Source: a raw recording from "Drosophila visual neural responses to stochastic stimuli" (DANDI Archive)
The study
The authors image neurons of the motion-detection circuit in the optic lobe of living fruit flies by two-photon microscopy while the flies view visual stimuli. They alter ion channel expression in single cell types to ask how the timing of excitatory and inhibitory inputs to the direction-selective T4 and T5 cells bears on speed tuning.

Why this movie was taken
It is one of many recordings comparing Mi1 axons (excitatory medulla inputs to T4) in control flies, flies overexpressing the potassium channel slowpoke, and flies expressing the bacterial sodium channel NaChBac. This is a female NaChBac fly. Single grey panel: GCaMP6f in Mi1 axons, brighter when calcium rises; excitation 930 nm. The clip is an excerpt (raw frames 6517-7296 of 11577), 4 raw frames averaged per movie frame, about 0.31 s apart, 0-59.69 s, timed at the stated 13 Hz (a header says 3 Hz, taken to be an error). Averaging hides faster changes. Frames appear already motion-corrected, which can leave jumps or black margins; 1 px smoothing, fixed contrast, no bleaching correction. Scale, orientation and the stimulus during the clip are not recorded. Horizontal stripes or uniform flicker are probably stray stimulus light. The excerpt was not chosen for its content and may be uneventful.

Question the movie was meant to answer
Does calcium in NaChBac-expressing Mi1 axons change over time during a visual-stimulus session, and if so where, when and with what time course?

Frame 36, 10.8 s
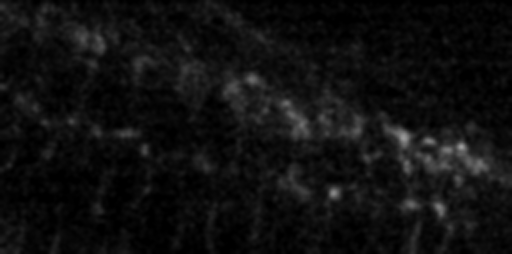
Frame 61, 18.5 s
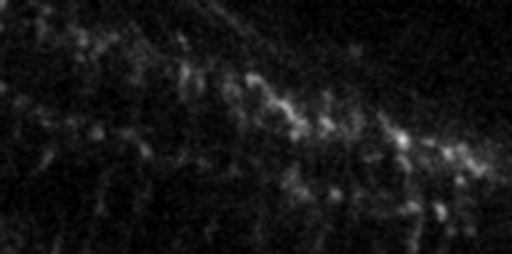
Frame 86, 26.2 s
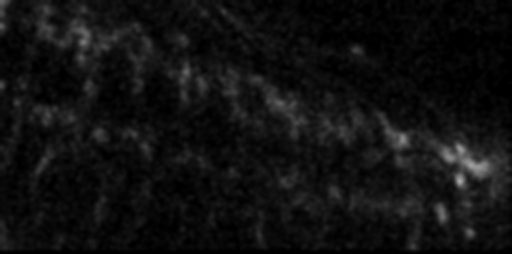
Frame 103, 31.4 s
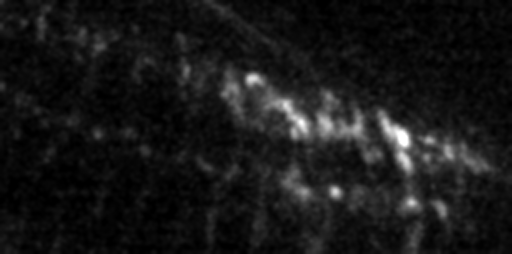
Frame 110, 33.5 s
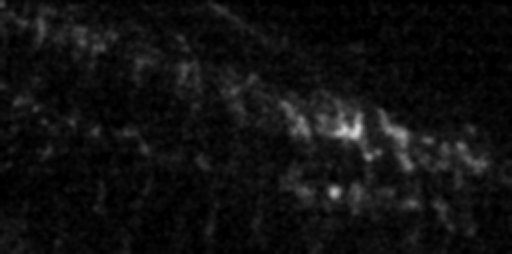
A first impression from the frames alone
Flanking columns open each widespread episode while the middle columns stay low; the middle is strongest in the opposite phase. At 6.8, 16.9, 26.2-27.1, 37.2 and 56.3-56.6 s, arbors at the opposite end, the far end or both are raised while the middle group is comparatively low. In the strong surges the middle group rises and the opposite end hardly joins. This near-antiphase layout recurs over several cycles, although focus contributes at 26.2 and 56.6 s. Mi1 cells are known from other work to have antagonistic centre-surround receptive fields. The pattern could therefore reflect stimulus layout (middle columns viewing another part of the display) or surround suppression of the middle by light on its flanks, with release when the epoch ends. The movie cannot separate these.

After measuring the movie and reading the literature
Fly vision columns differ in timing, without opposition
In one fly, columns at one end of the picture were brighter than the middle columns early in four of five stimulus-like episodes, but the two groups did not rise and fall in opposition, and the order in time could not be told from chance in so short a clip.

Mi1 cells form a retinotopic row. The first reader saw the ends of the row light up while the middle was low, with the middle strongest in the opposite phase, and suggested stimulus layout or surround suppression.

First, what failed. The receptive-field and flank-only tests cannot be run, because the stimulus is not stored. The time order I first took as the surviving result does not beat a circular-shift null (p=0.25-0.52). An isolated spot outside the band rises with the flanks, so movement or shared input may contribute to them.

What is seen: in 4 of 6 episode starts (6, 17, 37, 56.5 s) the opposite-end deep arbors reach dF/F 0.8-1.0 while the middle is at 0.06-0.37. The reverse layout is also real: 3 of 3 strong surges sit in the middle and hardly include that end. But the far end is higher late than early in 5 of 5 episodes, so 'flanks' means one end. Two quoted moments, 6.8 and 26.2 s, suffer from a dark lower field or poor image match.

Near-antiphase is not supported. Correlations with the middle are +0.39 left, +0.66 right (both above their null) and +0.21, not significant, for the deep left; all are higher outside surges. Regressing out image match removes the left correlation (0.06) and makes the deep-left one -0.17, a measurement against my reading, though image match itself follows signal. The middle falls at episode onset in 2 of 6 episodes, once from a decaying surge. In five of five episodes the deep left precedes the middle, by 0.27-0.85 s, but this reflects a late middle (p=0.07) rather than an early flank.

The best-supported cause of the timing is the stimulus. A slowpoke fly over the same raw frames shares the fast fluctuations (r=0.55 at one lag, SD 0.09), also without surges and in the left, middle and right separately. That is one pair of flies; most variance is unexplained. Why columns differ is untested: screen position, adaptation or inhibition would all do.

Across five other movies, none shows the two-flank pattern; one shows a clear one-edge gradient, one a weak one, one none, and two were not testable.

The source paper could not be opened. The nearest opened paper, PMC13211874, describes transient-plus-plateau Mi1 axon responses shaped by feedback inhibition. What is left is a description of unequal column time courses in one fly. Frame averaging could not create it; axial movement and the short excerpt could contribute.

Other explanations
1. Surround suppression of the middle by flank light, released at episode end. FOR: all three surges start near an episode end; middle builds late; correlation turns to -0.17 for leftM9 after image-match regression. AGAINST: raw correlations positive; middle falls at onset in only 2 of 6 episodes; no surge after the ends at 11, 21 and 51 s (3 of 6). A weak divisive surround remains possible. 0.1.
2. Focus or tissue movement giving part of the flank rises. FOR: low image match at 6.8 and 25.8-26.2 s; the isolated spot rises with the flanks; dark pixels near the left arbors also track the left trace (0.63). AGAINST: discrete arbors in the difference maps, normal match at the 17, 37 and 56 s openings, lateral shift at most 1 px, and the left trace shares the Slo fly's fast fluctuations whereas the spot hardly does (0.21, not above its noise). 0.15 as main cause.
3. Stray stimulus light. AGAINST: background subtracted, discrete arbors. The dark surround of the arbors does brighten, which may be out-of-focus arbor. 0.05.
4. NaChBac-specific slow build-up. AGAINST: ramps also occur in Slo 15982168; NaChBac 15982337 has sharp onsets. One control, not testable. 0.05.

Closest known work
Nearest opened: PMC13211874 (passages). Same: calcium imaging of Mi1 axon terminals, GCaMP6f; full-field light gives a transient then a plateau, made larger and slower to decay when C2 feedback is silenced; cites Arenz 2017 and others for centre-surround structure of lamina and medulla neurons. Differs: no NaChBac and, in passages read, no flank-versus-middle comparison. Left as new: only a description of unequal time courses along one row in one fly.
PMC6823504 (opened passages): Mi1 at about 13 Hz under full-field stochastic binary noise. Differs: voltage and glutamate sensors, filters only.
PMC8371135 (opened passages): centre-surround fields in Tm9 and CT1. Differs: other cells, bars.
PMC12487611 (abstract only): NaChBac in Kenyon cells lowers excitability.

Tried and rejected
Rejected: antiphase (lagged minimum for leftM9 -0.24 at about -1.8 s, inside its null). Rejected: surges masking an anticorrelation (removing them raises the correlation; log traces +0.44 left, +0.29 leftM9). Rejected as a firm claim, after the check: my earlier 'flank leads' (p=0.25-0.52). Rejected: the same noise repeating every 10 s in this clip (cross-epoch high-passed mean 0.0-0.33). Rejected: a two-flank pattern across flies. The square-wave fit put onset at 7.2 s, biased by surges; 5.6 s was set by eye, and starts of 5.2 and 6.0 s give leads of the same sign. The 48-51 s episode runs against the early-flank pattern: leftM9 is 0.61 higher late than early.
PROCESSING. Averaging 4 frames (0.31 s) limits timing but cannot make lags of 0.6-0.9 s or antiphase. Motion correction and a single plane leave axial movement untested. The 60 s excerpt gives five episodes, so a chance order is possible. Regions were chosen after seeing the data.

